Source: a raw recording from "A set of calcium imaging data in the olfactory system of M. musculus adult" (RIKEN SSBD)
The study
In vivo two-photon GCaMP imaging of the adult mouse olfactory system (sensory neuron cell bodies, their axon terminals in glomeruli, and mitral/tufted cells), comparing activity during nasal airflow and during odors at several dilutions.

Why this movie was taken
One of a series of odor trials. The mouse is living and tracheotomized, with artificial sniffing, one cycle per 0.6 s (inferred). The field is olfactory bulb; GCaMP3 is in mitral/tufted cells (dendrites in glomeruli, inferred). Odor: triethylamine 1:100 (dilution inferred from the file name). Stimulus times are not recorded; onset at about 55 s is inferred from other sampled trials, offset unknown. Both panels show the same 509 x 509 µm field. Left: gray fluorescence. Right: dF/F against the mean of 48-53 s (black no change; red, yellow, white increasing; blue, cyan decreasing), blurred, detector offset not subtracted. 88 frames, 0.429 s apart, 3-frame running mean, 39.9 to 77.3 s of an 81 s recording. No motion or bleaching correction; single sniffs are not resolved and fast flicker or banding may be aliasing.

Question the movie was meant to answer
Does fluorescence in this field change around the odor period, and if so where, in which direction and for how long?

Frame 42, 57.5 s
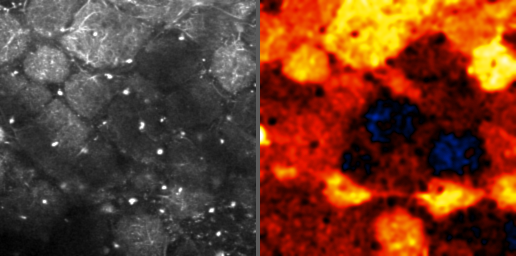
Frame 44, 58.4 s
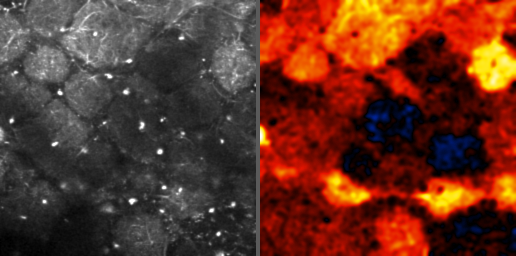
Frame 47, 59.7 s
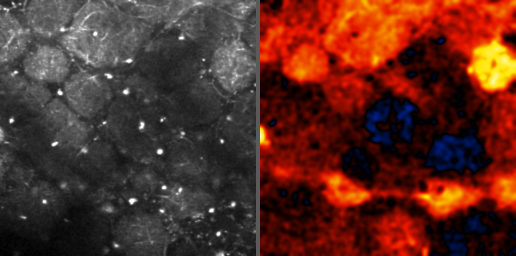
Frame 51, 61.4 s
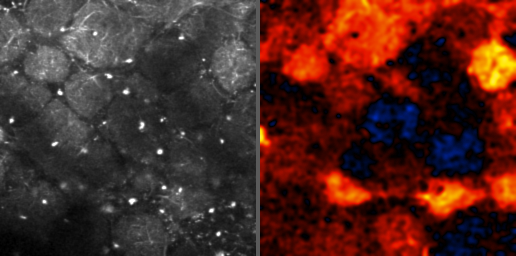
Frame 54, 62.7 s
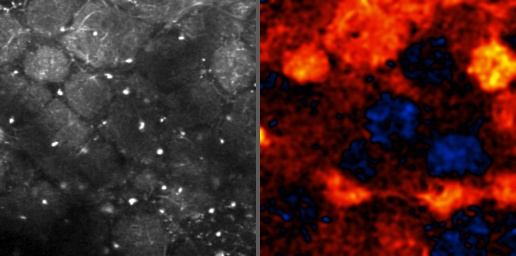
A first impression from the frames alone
A contiguous group of glomeruli goes below baseline amid strong excitation. Mitral/tufted tufts in adjoining glomeruli stay near baseline during the first second of the rise. They then fall below it by 57.5 s and hold their outlines until the shared drop. The right central dip deepens to about 9% below baseline while weakly excited tissue still surrounds it, so bleaching or a field-wide fall does not explain it. The delay and clustering suggest recruited local inhibition, probably periglomerular or short-axon, but loss of airflow-driven receptor input would look the same. The notes report the same central suppression in two other trials. Odor-evoked suppression is known; the open questions here are its clustering and mechanism.

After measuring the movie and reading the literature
Some glomeruli dim while their neighbours respond strongly
While an odor brightens most of one patch of mouse olfactory bulb, three of 28 sampled spots, each in a different glomerulus, dim by about 4-16% below rest in all three recordings of that patch; this is a known type of odor suppression, and its cause is untested here.

Three of 28 sampled discs, one in each named glomerulus, fall below their resting level during triethylamine in all three trials of this field. Nothing available tests why: there is no axon-terminal imaging, receptor block, blank-air trial or second animal.

In the main movie the left central glomerulus settles at -7.9%, the right central at -10.9% and the smaller one at -4.9% by 63-67 s. Excited ROIs are then at +27 to +58% and weak tissue at +6 to +11%. The dark areas have glomerular outlines. Registering frames or leaving the display gamma in place changes the size but never the sign. The weakest repeat is the small glomerulus in other3, -2.7% after registration. Scattered light from bright neighbours could only hide such dips, and a three-frame mean cannot make a ten-second one. Focus change and blood absorption cannot be measured; bright spots in the right glomerulus dim in some trials, so this rival stays open at about 8%.

Three parts of the first reading weaken. The delay depends on how much surround light is removed. The grouping is not above chance in any trial or for the three named glomeruli, p = 0.33-0.43, although the same test detects a tight artificial cluster. There is no shared return: the left one rebounds to about +6%, whereas the other two stay low. That last contrast is less special than it looks, because 13 of 28 discs undershoot after the odor in every trial.

The suppressed glomeruli are the weakest responders at odor onset (rank correlation of peak and late response 0.88-0.94), and others are excited first and dip slightly in some trials. The best account is suppression of ongoing mitral/tufted activity in glomeruli the odor barely drives. Lateral inhibition and reduced sensory input remain about equally likely. The nearest paper opened, PMC8059884, found that suppressed calcium usually accompanies reduced glutamate, but also that in anesthetized mice calcium suppression was the commoner of the two.

Suppressed glomeruli beside excited ones, and a lack of consistent clustering, are already in print. The likely source paper, Iwata et al. 2017, could not be read, and the file name places this movie in its Figure S4A-B, so it may plot the result. What remains is one more example and one glomerulus that rebounds in three of three trials.

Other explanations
1. Reduced sensory or airflow-driven input. For: artificial sniffing may supply ongoing drive (inferred from the record); glutamate usually falls with calcium in PMC8059884. Untested here. About 45% as mechanism.

2. Interglomerular inhibition. For: strong excitation nearby; calcium suppression commoner than glutamate suppression in anesthetized mice. Against as argued by the first reader: delay is model-dependent and clustering is not above chance. Neither excludes it. About 40% as mechanism.

3. Blood absorption, z-shift or shading. For: slow fall in C2; C2 bright spots at -7 to -9% in main, but -2 to -13% in other2 and -8 to -12% in other3, with 3-5% frame noise; widespread undershoot after the odor. Against: glomerular borders, same three each trial, C1 reversal. z-motion and vessel diameter cannot be tested. About 8% for C1-C3 together.

4. Bleaching. Against: main pre-odor slopes +0.01, +0.19 and -0.17%/s for C1-C3 and C1 rebound. For a small part: baseline is slightly lower in main (trial 3) than in trial 2, though trial 1 is lowest. Under 3%.

5. Neuropil, offset or display processing. Scatter is positive and can only hide a dip; an unsubtracted offset shrinks it; the gamma changes size but not sign. Under 2%.

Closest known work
- PMC8059884 (opened): nearest paper opened. Same: MT glomerular calcium suppression during odor, including double-tracheotomized anesthetized mice. Differs: also images glutamate; suppression in 1.8% of pairs anesthetized, 21% awake. Left as new here: only a further example, one odor and one field.
- PMC11908152 (opened): excited and suppressed MT glomeruli in one field, suppression growing with excitation, 'no evident consistent clustering' of response types. Differs: awake, concentration series.
- PMC6474342, Economo et al. 2016 (tried, not in the open collection): selective inhibition among MT glomeruli by title and citing papers. Probably closer; not read.
- PMC6367436 (opened): lateral inhibition from few, unorganized glomeruli, similarity independent of distance. Electrophysiology, not odor imaging.
- PMC7335155 (opened): sensory neuron imaging; inhibitory responses mentioned, more easily detected in glomeruli than in cell bodies.
- PMC13116878 (opened): basal glomerular activity is partly airflow-driven, and the paper notes 'Inhibited-glomeruli'. Awake, different sensor.
- Inagaki et al. 2020 (reference list only; not read).

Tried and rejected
- Clustering above chance: rejected by permutation in 3 of 3 trials and for the three named. The positive control was detected, but 3 units give little power for loose grouping.
- Delay as evidence of recruited inhibition: shortened by surround subtraction; in other3 C2 is already -3.8% at 55.6-56.9 s. The 3-frame mean blurs onset by about one frame each side.
- Bright-spot control for absorption: inconclusive, and partly against a purely neural reading in C2. An earlier version of the script failed.
- Lateral motion, gamma, bleaching, saturation (0.1% of values): none produces the dips. z-motion untestable.
- Projection, averaging, excerpting: single-plane movie; a 3-frame mean and light smoothing cannot make a 10 s dip. The excerpt starts at 39.9 s and ends at 77.3 s, so full recovery is not seen.
- Source paper and Economo 2016 not readable here.

